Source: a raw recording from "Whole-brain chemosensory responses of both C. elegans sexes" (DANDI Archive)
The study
The authors record neurons across the head and tail of adult C. elegans hermaphrodites and males (NeuroPAL strain with GCaMP6s in all neuronal nuclei) while food, pheromone, odour, salt, osmotic and toxic cues flow past the nose in random order, each for 15 s followed by 45 s of buffer, to compare chemosensory responses between the sexes.

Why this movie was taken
It is one recording of many and was not chosen for what it shows. An adult male, folded in a U-shaped microfluidic trap, gets E. coli OP50 supernatant (food) from 15.0 to 30.1 s, its first presentation in the recording; buffer flows before and after. Left panel: whole field, head on the left (nose up), tail on the right, mid-body out of view; green is GCaMP6s (brighter means more calcium), magenta a calcium-insensitive red marker of neuronal nuclei. Small specks along the body can be gut autofluorescence. Right panel: the same head enlarged 2x, GCaMP6s alone in gray. Spinning-disk confocal, each frame a maximum projection of 23 planes, so nuclei at different depths can overlap. 160 frames, 0 to 59.77 s; 0.4 µm per pixel (left panel). Contrast is fixed; motion and bleaching are not corrected; no cell identities are labelled.

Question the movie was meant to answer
Does GCaMP6s signal in any nuclei of the head or tail change around the food delivery or its removal, and if so, where and when?

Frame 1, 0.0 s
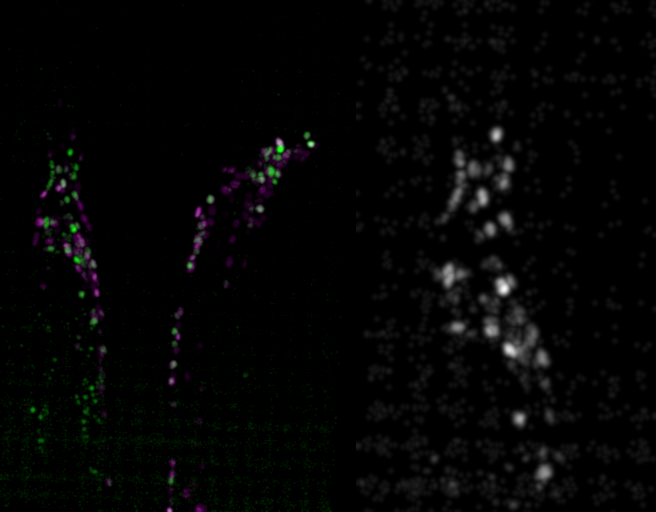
This adult male's nervous system works at two ends: head ganglia around the nerve ring, which sense and integrate, and an enlarged tail set of male-specific neurons, including ray neurons, used in mating. The ventral cord links them, and its motor neuron nuclei form the single file leading out of each end. In the head, amphid chemosensory neurons send dendrites to the nose tip, where receptors turn dissolved cues into calcium changes that pass to interneurons. In other work, some amphid neurons (such as AWA) respond when food cues arrive, whereas AWC is quieted by them and fires on their removal. GCaMP6s in the nuclei follows these changes somewhat smoothed, so the test is which nuclei brighten or dim from 15 s, and again after 30.1 s. Tail neurons could change through relayed signals or on their own.

The worm is now in buffer, before its first food. Nuclei already differ widely in GCaMP6s: an anterior group and a denser group behind it, which position alone does not assign to particular ganglia, each contain bright and faint cells, and several tail nuclei are bright. One frame cannot separate resting calcium from expression level, so this is the baseline. Mid-body specks without red marker are probably gut granules.

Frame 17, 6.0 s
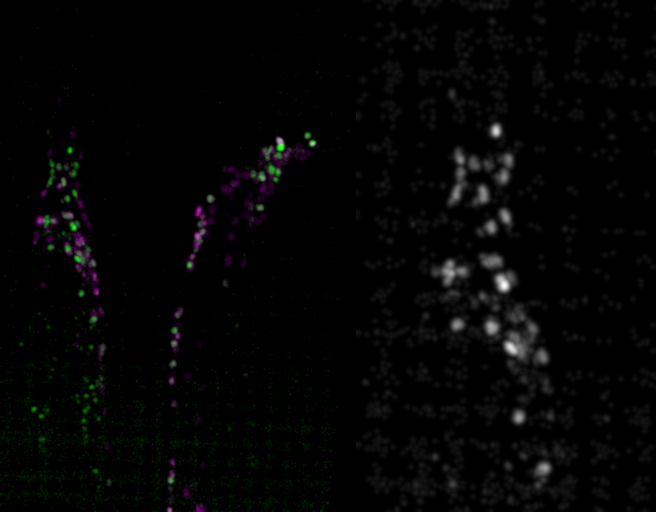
The male's head and motor cord are switching state together in plain buffer, so this is spontaneous activity, not a food response. Two adjacent nuclei at the front of the denser head group, just anterior to its brightest cell, stay faint until nearly 5 s and then about double their GCaMP6s by 6.0 s. Motor-cord nuclei near the tail start to rise in the same second, which links head and cord and argues against a local focus shift. Command interneurons recruiting motor neurons would fit: in other work AVA is coupled to A-type motor neurons by both electrical and chemical synapses (PMC5780044). Nothing here identifies these cells.

Other neurons go quiet over the same seconds. A nucleus at the rear end of one edge of the anterior group loses more than half its GCaMP6s, and two cord nuclei near the tail begin to fade. The signal labelled as the red marker rises and falls in the same cells, by even larger factors, so in this recording it is not behaving as calcium-insensitive and cannot vouch for or against movement. Any food response must be judged against this shifting baseline.

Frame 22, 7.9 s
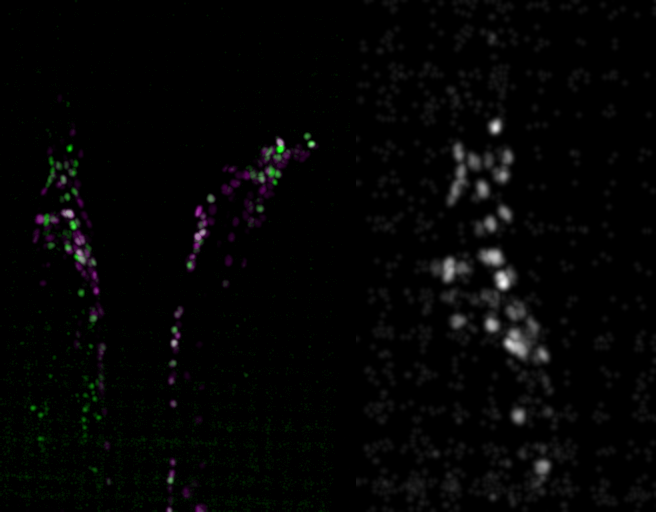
The spontaneous state keeps building through head and cord, still in buffer about 7 s before food. The two adjacent nuclei at the front of the denser head group double their GCaMP6s again between 6.0 and 7.9 s, climbing steeply, and parts of the rear bright cluster begin to rise with them. A climb that has run for about 3 s without turning down looks more like sustained depolarisation than a brief sensory transient, though nuclear GCaMP6s also slows the apparent rise. Most anterior-group nuclei change far less, so a focus change is unlikely to explain it.

At least two nuclei of the motor cord near the tail gain GCaMP6s by half or more over the same two seconds, in step with the head pair, while two of their neighbours keep fading. In other work, AVA command interneurons rise together with A-type motor neurons during reversal states, even in restrained worms. Joint onset at the two ends supports such a link here, but without identities it remains a guess.

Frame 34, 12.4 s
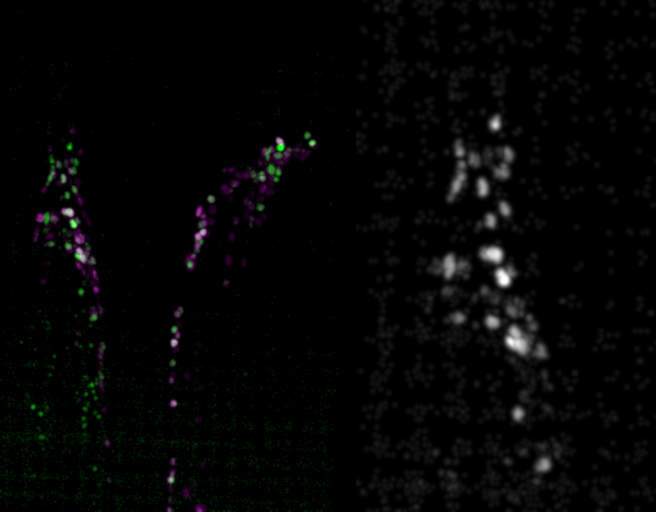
The head pair moves from climbing to holding as the wider state becomes established. The two adjacent nuclei at the front of the denser head group gain GCaMP6s until about 10.5 s and then stay near that level to 12.4 s, about five times their starting brightness. The rear bright cluster has risen too, and the cell just behind the pair brightens toward the limit of the display. A plateau supports sustained depolarisation over a brief burst, and it shows these cells will already be high when food arrives.

The motor cord leading out of the tail takes two opposite sides. Several nuclei rise severalfold, including one farther toward the mid-body that roughly doubles its GCaMP6s in this interval, while two lying between the risers fade. Neighbours changing in opposite directions cannot be explained by a common shift in depth, and would fit A-type and B-type motor neurons, which serve backward and forward movement (PMC5780044), though identity is a guess. Several cells in the rear part of the anterior group rise more slowly in the red-labelled signal, which again follows activity. Food is still over 2 s away, so all this is spontaneous.

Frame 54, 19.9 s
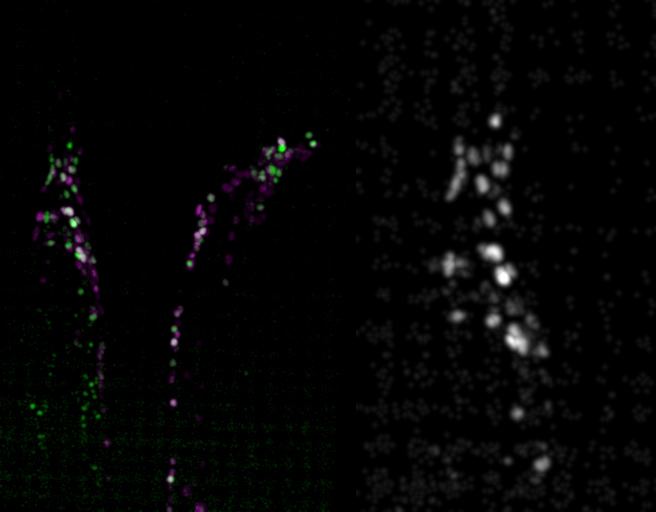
A neuron in the anterior head group switches on just after food reaches the nose. A nucleus beside the bright cell in the rear of that group, almost dark before, becomes visible in GCaMP6s at about 17 s and has more than doubled by 19 to 20 s. In the red-labelled signal, which follows activity in this recording, the same nucleus starts to rise at about 16.2 s and is up about sixfold by 19 s. A delay of a second or two fits fluid exchange plus the indicator's lag. In other work, ON sensory neurons respond within 15 s of bacterial cues (PMC13661047), so this is probably a chemosensory cell or one close downstream, not identified. In two other males of this dataset an anterior-group nucleus likewise turns on within about 2 s of food; two worms given plain buffer show none.

A faint nucleus in the denser group, just ahead of its rear bright cluster, loses about a third of its signal from 17 s, a candidate for food inhibition. The head pair's plateau crosses 15.0 s unchanged. One cord nucleus near the tail flares from 16.2 to about 18.8 s in the red-labelled signal without a clear GCaMP6s change, so it is only a candidate.

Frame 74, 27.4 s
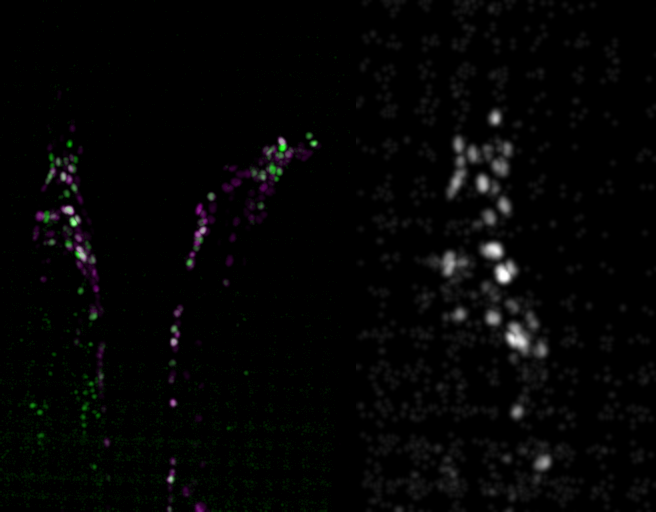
The food-responsive neuron in the anterior group stays on while food keeps flowing. From 19.9 to 27.4 s its GCaMP6s remains about double its level before food, with at most slight fading, so its response is sustained rather than a brief onset burst. The faint nucleus just ahead of the rear bright cluster finishes its fall by about 23 s and stays low, which makes quieting by food more likely than flicker.

The spontaneous head state continues beside this response. The pair at the front of the denser head group keeps most of its GCaMP6s, a plateau now about 17 s long, and the active cord nuclei also stay high. Food therefore adds a local sensory-like response without visibly switching the motor-related network. In other work, bacterial cues drive command neurons only after tens of seconds (PMC13661047).

In the tail, one small nucleus gives a transient of about 1.5 s at 21.8 s in the red-labelled signal. It did the same at 6.8 and 13.2 s, so this is a local rhythm rather than a reaction to food. The main tail cluster is otherwise largely unchanged.

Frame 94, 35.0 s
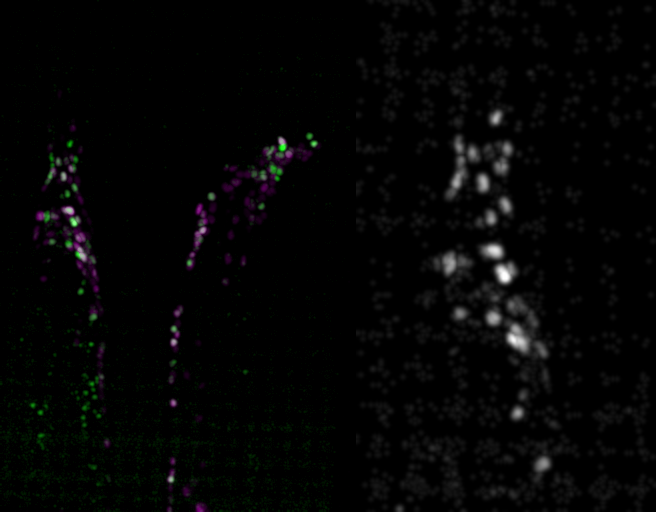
The food-responsive neuron in the anterior group switches off when food is withdrawn. Its signal holds to 30.1 s, starts to drop at about 31 s, passes its half-way point near 32.3 s, and by 35.0 s is close to its level before food, in both GCaMP6s and the red-labelled signal. Turning on and off with the same lag of about a second ties this cell to the stimulus far better than either edge alone.

The faint nucleus just ahead of the rear bright cluster does the opposite. It stays low to about 32 s and then recovers, gaining about half again in GCaMP6s by 35.0 s. This is what a cell quieted by food would do, as AWC does in other work, though its changes are slower and its identity is unknown. Two weaker neighbours peak near 34 s only in the red-labelled signal, and one began rising before removal, so they are poorer candidates.

The head pair holds its high GCaMP6s across removal. A tail nucleus flashes at 30.1 s, but this fits its own earlier rhythm. A small nucleus beside the tail appears around then too, with a slight tail twitch, so movement may contribute.

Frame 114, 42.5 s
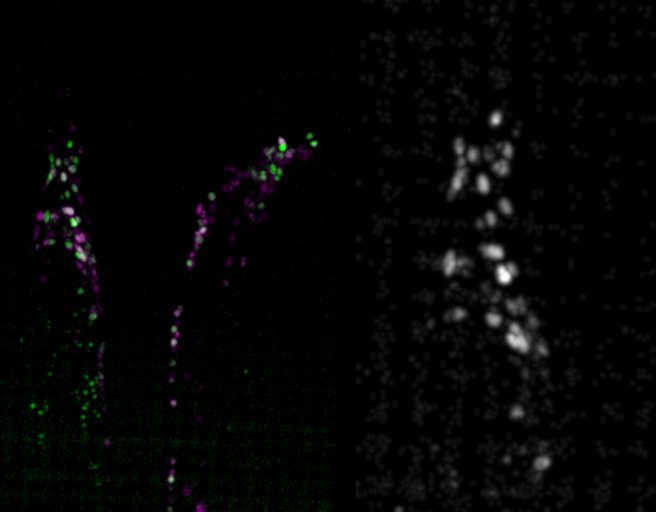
The head finishes recovering from food during renewed buffer. The faint nucleus just ahead of the rear bright cluster keeps gaining GCaMP6s from 35.0 to about 41 s and returns to roughly its level before food, so its dip spans the food pulse with a slow recovery. That course fits a cell quieted by food, although one pulse cannot exclude a chance dip. The food-responsive anterior nucleus stays off.

The pair at the front of the denser head group still has high GCaMP6s and declines only slightly, no more than bleaching could cause, since steady nuclei fade by a similar amount. Its plateau has now lasted over 30 s, spanning food arrival and removal, so it probably reflects internal network activity.

Across the head from the pair, two nuclei begin to rise after about 38 to 40 s in the red-labelled signal, with little change in GCaMP6s. They start some 8 to 10 s after removal, so their link to food is doubtful. The small tail nucleus flashes again at 36.1 s, continuing its rhythm of one brief transient every 6 to 9 s. The main tail cluster is otherwise steady.

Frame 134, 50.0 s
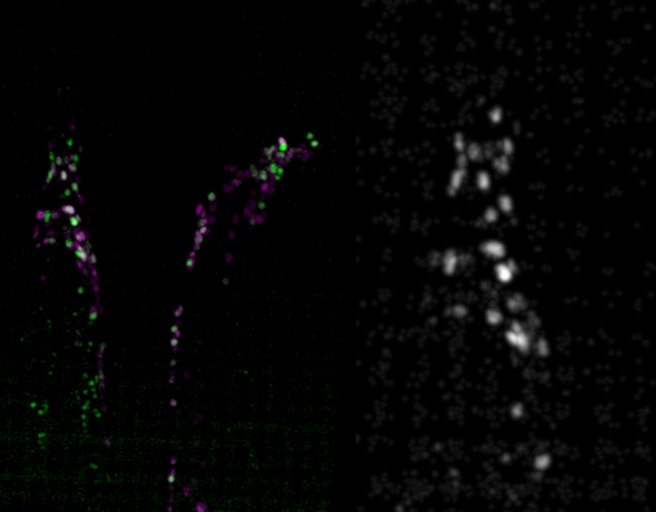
A neuron in the tail fires abruptly at 44.7 s, about 15 s after food removal. Its GCaMP6s rises about sixfold within one frame, under half a second, then halves over about 3 s and is nearly back by 50.0 s. Two neighbours follow over the next one to two seconds in the red-labelled signal. The tail jerks by about half a micrometre as this starts, but the slow decay after it settles points to calcium rather than movement. In other work, the enteric motor neurons AVL and DVB fire all-or-none signals with each defecation cycle, about every 45 s (PMC9120479). An enteric or other tail motor event is possible here, but no cell is identified and one event cannot be tied to food.

The small nucleus beside the tail brightens during the jerk and disappears after it, so part of its change may be movement. The rhythmic tail nucleus flashes at 43.6 s.

In the head, the pair keeps high GCaMP6s with almost no further loss. Its plateau has lasted about 40 s. The nucleus that dipped during food stays at its recovered level, and the food-responsive nucleus stays off.

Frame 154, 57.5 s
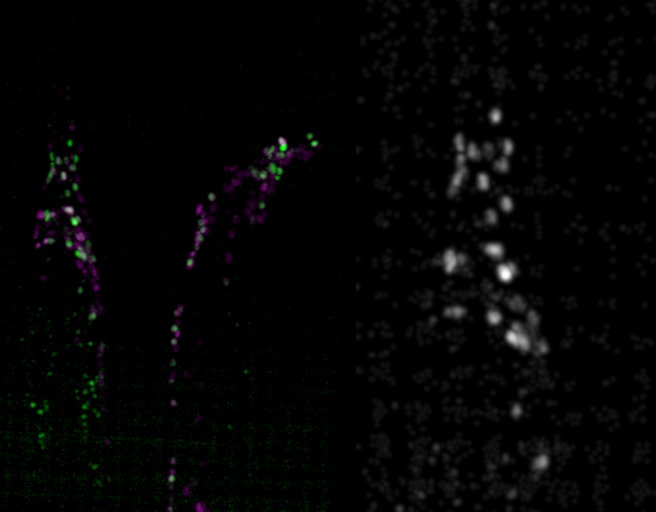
The spontaneous state that has held since before food begins to end, in head and cord together. The pair at the front of the denser head group keeps its GCaMP6s to about 55 s and then loses roughly a fifth by 57.5 s. Active cord nuclei near the tail and part of the rear bright cluster decline over the same seconds, and an anterior cell that had joined the state falls in the red-labelled signal from about 53 s. Decline at separate places in step, faster than the slow bleaching of steady nuclei, points to falling calcium in one network rather than a local depth shift. The bright cell just behind the pair sits too near the display limit to show a modest loss.

The nucleus that dipped during food dims again from about 56 s, now without any stimulus. It had also brightened as the state began, so food is not its only influence, which lowers confidence in it as a food-inhibited cell. The nuclei across the head that rose earlier brighten further, mainly in the red-labelled signal. The rhythmic tail nucleus flashes at 53.0 s. Nothing resembles a delayed food response.

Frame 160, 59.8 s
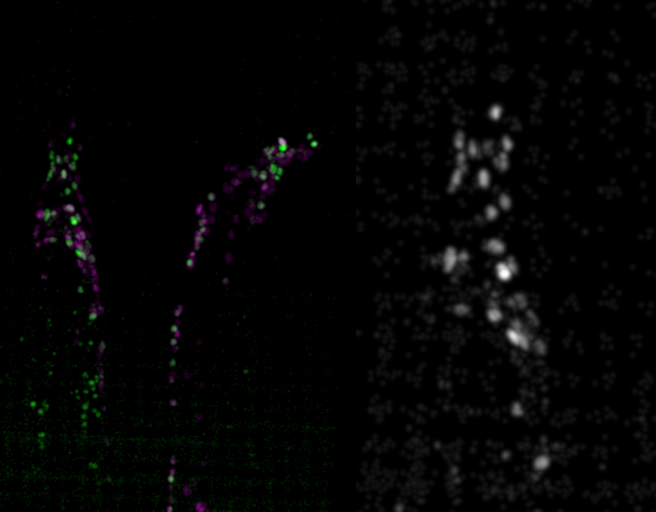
The head pair continues to lose GCaMP6s, by about a third between 57.5 and 59.8 s, as the spontaneous state winds down. Its signal is now a little over half its level at 50 s, though still about twice that of the first seconds. Cord and near-tail nuclei that rose with it keep falling, so this is a network change and not bleaching or a shift in depth of one part of the head. The red-labelled signal falls in all these cells as well, and so gives no separate check on movement.

Two head nuclei that faded as the state began start to rise again in the red-labelled signal. This resembles the return of an opposing network state, such as forward after reversal, but that is a guess. The change comes more than 20 s after food removal, so the state is probably ending on its own.

This trial therefore holds one clear food response, in the anterior-group nucleus that turned on and off with the stimulus, and one candidate inhibited nucleus, against a larger spontaneous state. Repeated pulses with identified nuclei would test both.

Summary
The adult male senses water-borne cues at the nose. Sensory neurons feed head interneurons, which drive motor neurons along the ventral cord; a large tail ganglion serves mating. Nuclear GCaMP6s reports calcium with some smoothing. The signal labelled as the red marker also rises and falls severalfold in many nuclei, so here it follows activity and cannot serve as a calcium-insensitive reference. The two signals may be exchanged or mixed.

The largest event was internal. In buffer, two adjacent nuclei at the front of the denser head group gained GCaMP6s from about 5 s and reached a plateau of about five times their start by 10 to 12 s. Part of the rear bright cluster and several motor-cord nuclei near the tail rose with them, while other cord and head nuclei fell. This state crossed the whole food pulse and began to end, in head and cord together, at about 55 s.

During food, one anterior head nucleus switched on and then off. In the tail, one small nucleus flashed every 6 to 9 s, and another fired abruptly at 44.7 s.

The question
Yes. In the head, a nucleus beside the bright cell in the rear of the anterior group begins to rise about 1.2 s after food arrives. It more than doubles in GCaMP6s and rises about sixfold in the red-labelled signal by 19 s, stays on, starts to fall at about 31 s, and is near its earlier level by 35 s. Two other males given food show a similar anterior-group nucleus; two plain-buffer worms, both hermaphrodites, show none.

A faint nucleus ahead of the rear bright cluster dims from about 17 s and recovers from about 33 to 41 s. It is a candidate for inhibition by food, but it also follows the spontaneous state.

No tail change is clearly tied to food. A cord nucleus near the tail flared briefly at 16.2 s in the red-labelled signal only, and the tail flash at 30.1 s fits that cell's own rhythm. Weak or overlapping responses could still be missed, and this is one presentation.

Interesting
1. The head pair, rear cluster and cord nuclei rise and later fall together, while neighbouring cord nuclei do the reverse. They may be a reversal-command network with A-type motor neurons on one side and B-type on the other, since AVA is coupled to A-type cells in other work (PMC5780044). Confidence in the joint change is high, in identity low. NeuroPAL identification, then silencing AVA, would test it.

2. The food response appears while this state is high and does not visibly alter it. In other work, sensory ON and OFF cells follow bacterial cues within 15 s while command neurons respond after tens of seconds (PMC13661047). Sensory input may thus be registered without switching the motor state. Confidence in the response is high, in this reading moderate. Repeated pulses sorted by the pair's state would test it.

3. The rhythmic tail nucleus flashes for about 1.5 s as the tail twitches slightly, and the 44.7 s burst begins with a larger jerk. Tail motor neurons, or an enteric event like DVB firing (PMC9120479), could explain them. Confidence in the 44.7 s burst is good because GCaMP6s shows it; the rhythm appears mainly in the red-labelled signal. Longer recordings with identified cells would show whether the events recur on a defecation cycle.

